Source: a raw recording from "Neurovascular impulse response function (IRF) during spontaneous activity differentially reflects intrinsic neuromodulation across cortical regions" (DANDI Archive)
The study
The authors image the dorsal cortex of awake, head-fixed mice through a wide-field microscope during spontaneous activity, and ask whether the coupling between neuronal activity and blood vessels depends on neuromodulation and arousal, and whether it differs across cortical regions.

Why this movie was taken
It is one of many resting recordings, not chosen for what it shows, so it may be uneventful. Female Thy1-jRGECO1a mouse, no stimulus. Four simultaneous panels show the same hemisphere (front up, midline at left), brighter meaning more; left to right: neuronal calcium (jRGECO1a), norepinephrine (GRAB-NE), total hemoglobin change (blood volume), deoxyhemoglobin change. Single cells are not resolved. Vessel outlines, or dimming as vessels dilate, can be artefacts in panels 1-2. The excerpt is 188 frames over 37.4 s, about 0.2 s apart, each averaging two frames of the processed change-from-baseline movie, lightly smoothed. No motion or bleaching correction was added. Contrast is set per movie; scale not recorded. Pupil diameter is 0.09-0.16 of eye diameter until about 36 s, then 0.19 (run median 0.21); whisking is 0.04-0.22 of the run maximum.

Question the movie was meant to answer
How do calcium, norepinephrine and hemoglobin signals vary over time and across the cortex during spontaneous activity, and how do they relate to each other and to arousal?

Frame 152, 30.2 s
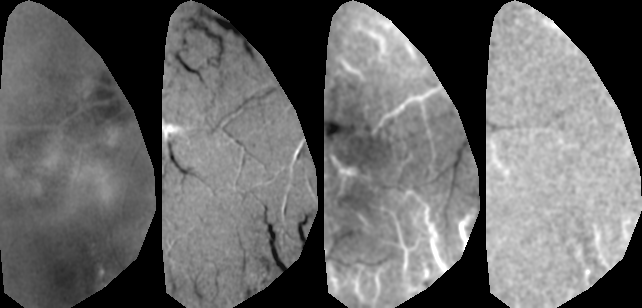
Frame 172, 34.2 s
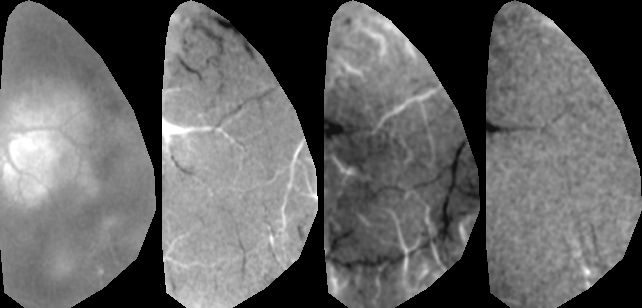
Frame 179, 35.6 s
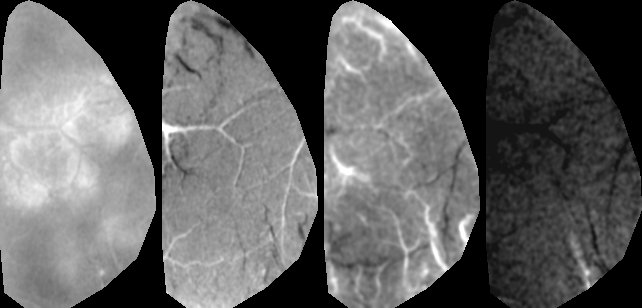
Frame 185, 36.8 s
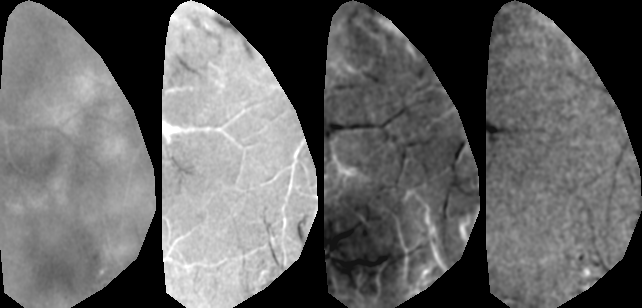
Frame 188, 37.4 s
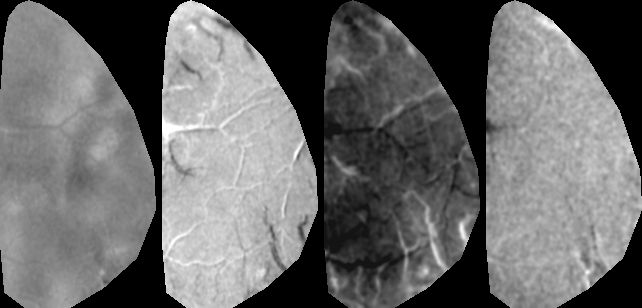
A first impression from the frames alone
Microarousal-like sequence: deep silence, medial burst, oxygenated flood, largest burst, then wider pupil, with GRAB-NE above what hemoglobin predicts. Seen: neurons enter one of the deepest widespread silences at about 33.0 s. Medial neurons burst at 34.2-34.4 s, blood volume peaks at 34.8-35.2 s and deoxyhemoglobin reaches its lowest near 35.6 s. A sensorimotor ring fires most strongly near 36.0 s while volume falls. From the background and notes: the pupil widens to 0.19 after about 36 s, and GRAB-NE then becomes brighter than its earlier relation to hemoglobin predicts, outside frontal cortex. Established: norepinephrine rises accompany brief arousals and can constrict vessels. Inference: this may be one state transition whose cortical and vascular signs begin 2-3 s before the pupil, although pupil lag alone could explain part of that order. It is a single event at the end of the excerpt.

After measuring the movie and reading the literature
Arousal-like burst; its order did not repeat
Near the end of this recording a deep quiet spell was followed by a dip in deoxygenated blood, the largest neuronal burst and a wider pupil, but that full order appeared in none of four other recordings with pupil data, and the apparent extra norepinephrine signal was about what the neuronal burst itself predicts.

What cannot be tested comes first: there is no EEG to call this a microarousal, no mutant sensor to call the GRAB-NE excess norepinephrine, and the pupil comes in 1.5 s bins. The full sequence occurs in one clip and in none of four other recordings with pupil data.

In this clip the order is real. Whole-field calcium is lowest at 33.0 s, medial cortex bursts at 34.2-34.6 s, blood volume peaks at 34.8-35.2 s, deoxyhemoglobin is lowest at 35.6 s and the largest burst comes at 36.0 s. The pupil goes from 0.11 to 0.19 in the bin starting at 36 s. GRAB-NE ends 0.76% above its hemoglobin fit, about three times the held-out spread, frontal cortex included.

Much of it is ordinary. Seven earlier blood-volume peaks were each followed by a deoxyhemoglobin low within 0.8 s. The last fall in blood volume is the largest, but its trough had been reached before. Medial cortex was darker at 26.2 and 29.8 s, and clipping hides the true depth. Before 31 s, all five features coincide in 13% of windows, though never in this order. The strong element is the burst, far above anything earlier, also after hemoglobin regression.

The excess largely follows calcium. Adding calcium at 0-2 s lags brings it from 0.79 to -0.05, and time-shifted calcium never does. The same holds in rec_16124039 (same mouse) and rec_16124020 (Thy1_288), though the latter is over-corrected, so the model is not exact. Two recordings go the other way: rec_16124021 shows no excess and rec_16124003 neither burst nor excess. The fit also extrapolates in calcium. So no excess beyond the usual calcium relation is needed, but release is not excluded. GRAB-NE mirrors blood volume near zero lag in all six movies, as absorption would, and published crosstalk adds only 0.08-0.24%.

The core of burst, deoxyhemoglobin low and pupil rise is present in three of five recordings, two mice. I read it as a small arousal-like transition. The nearest opened paper, PMC5105162, already shows norepinephrine axons active before pupil dilation at rest; PMC9941497 shows constriction at microarousals. The dataset's description frames norepinephrine, pupil and constriction together; the paper itself was not readable. What is left is one four-signal example.

Averaging two frames cannot make the order, but the excerpt stops 1.4 s after the burst and was drawn from the pupil-variable half of the run. Pupil-aligned averages over whole runs would decide it.

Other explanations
1) Chance alignment of ordinary parts (about 0.3). Seven earlier blood-volume peaks (2.0, 7.2, 12.0, 17.6, 19.6, 24.0, 30.8 s) were each followed 0.4-0.8 s later by a deoxyhemoglobin low, with no comparable pupil step. A bottom-3% silence falls in 42-57% of random windows. In this clip before 31 s, ranked within itself, all five features coincide in 13% of windows and the order alone in 17%, both together in 0% (windows overlap). Against: burst size is well above anything earlier in the clip.
2) GRAB-NE excess is partly optical (about 0.4 as a main contributor). GRAB-NE is anticorrelated with blood volume near zero lag in all six movies (r -0.46 to -0.84). Adding hemoglobin lags of 0-0.4 s halves the excess to 0.38, still above the in-fit maximum of 0.31. Published red-to-green crosstalk of 3-9% gives 0.08-0.24%, a part only.
3) Norepinephrine constriction causes the last blood-volume fall (about 0.15). It is the largest fall, but the trough (-1.07 uM) was reached before (-1.12, -1.06) without a comparable pupil step. A calcium-only response was too weak a model to test it (training r 0.28-0.51).
4) Cortex leads the pupil by 2-3 s as a trigger (about 0.1). Only the silence leads by that much, and silences are frequent.
(2)-(4) are not exclusive of the best explanation.

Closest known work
Nearest: PMC5105162 (opened): norepinephrine axon activity precedes pupil dilation during stillness in mice. Same: norepinephrine and small pupil dilations at rest. Differs: axon imaging, no blood signals, no preceding silence.
PMC9941497 (opened): arterioles constrict at microarousals from NREM and intermediate sleep. Same: constriction with brief arousal. Differs: two-photon, EEG-scored sleep, no calcium or norepinephrine map.
PMC7758068 (opened): blood volume rises and its low-frequency oscillations grow in sleep in head-fixed mice, which often fall asleep. Differs: no norepinephrine sensor.
PMC12828892 (opened): discusses cortical activation preceding pupil dilation. Differs: EEG, no hemodynamics.
PMC11177117 (opened): imaging system with the same red indicator and a green GRAB sensor (acetylcholine); 3-9% crosstalk and the hemoglobin artefact. Methods, not arousal.
Left as new: one four-signal example of the sequence; no new relation is established.

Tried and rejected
- Calcium-only blood-volume response: training r 0.28-0.51 by region, too weak to judge the last fall.
- Crosstalk as the full cause of the GRAB-NE excess: 0.08-0.24% against 0.76%.
- Non-frontal restriction of the excess: map is positive almost everywhere.
- Added regressors alone removing the excess: rejected by the shifted-calcium control in three recordings.
- Whole-clip random windows: all five features in 11% of windows, but these overlap the event; repeated on the part before 31 s: 13% for all five, 0% with the order.
- Event choice: pupil rises were picked by eye, one per movie; the main event was chosen after looking; ranks are per clip.
- Processing: averaging two frames blurs timing by about 0.2 s and cannot make the order; display clipping affects up to 10% of calcium pixels and can change the silence ranking. The excerpt ends 1.4 s after the burst, so the pupil's and GRAB-NE's later course is cut off, and it was drawn from the half of the run where pupil varies most, which favours pupil steps.

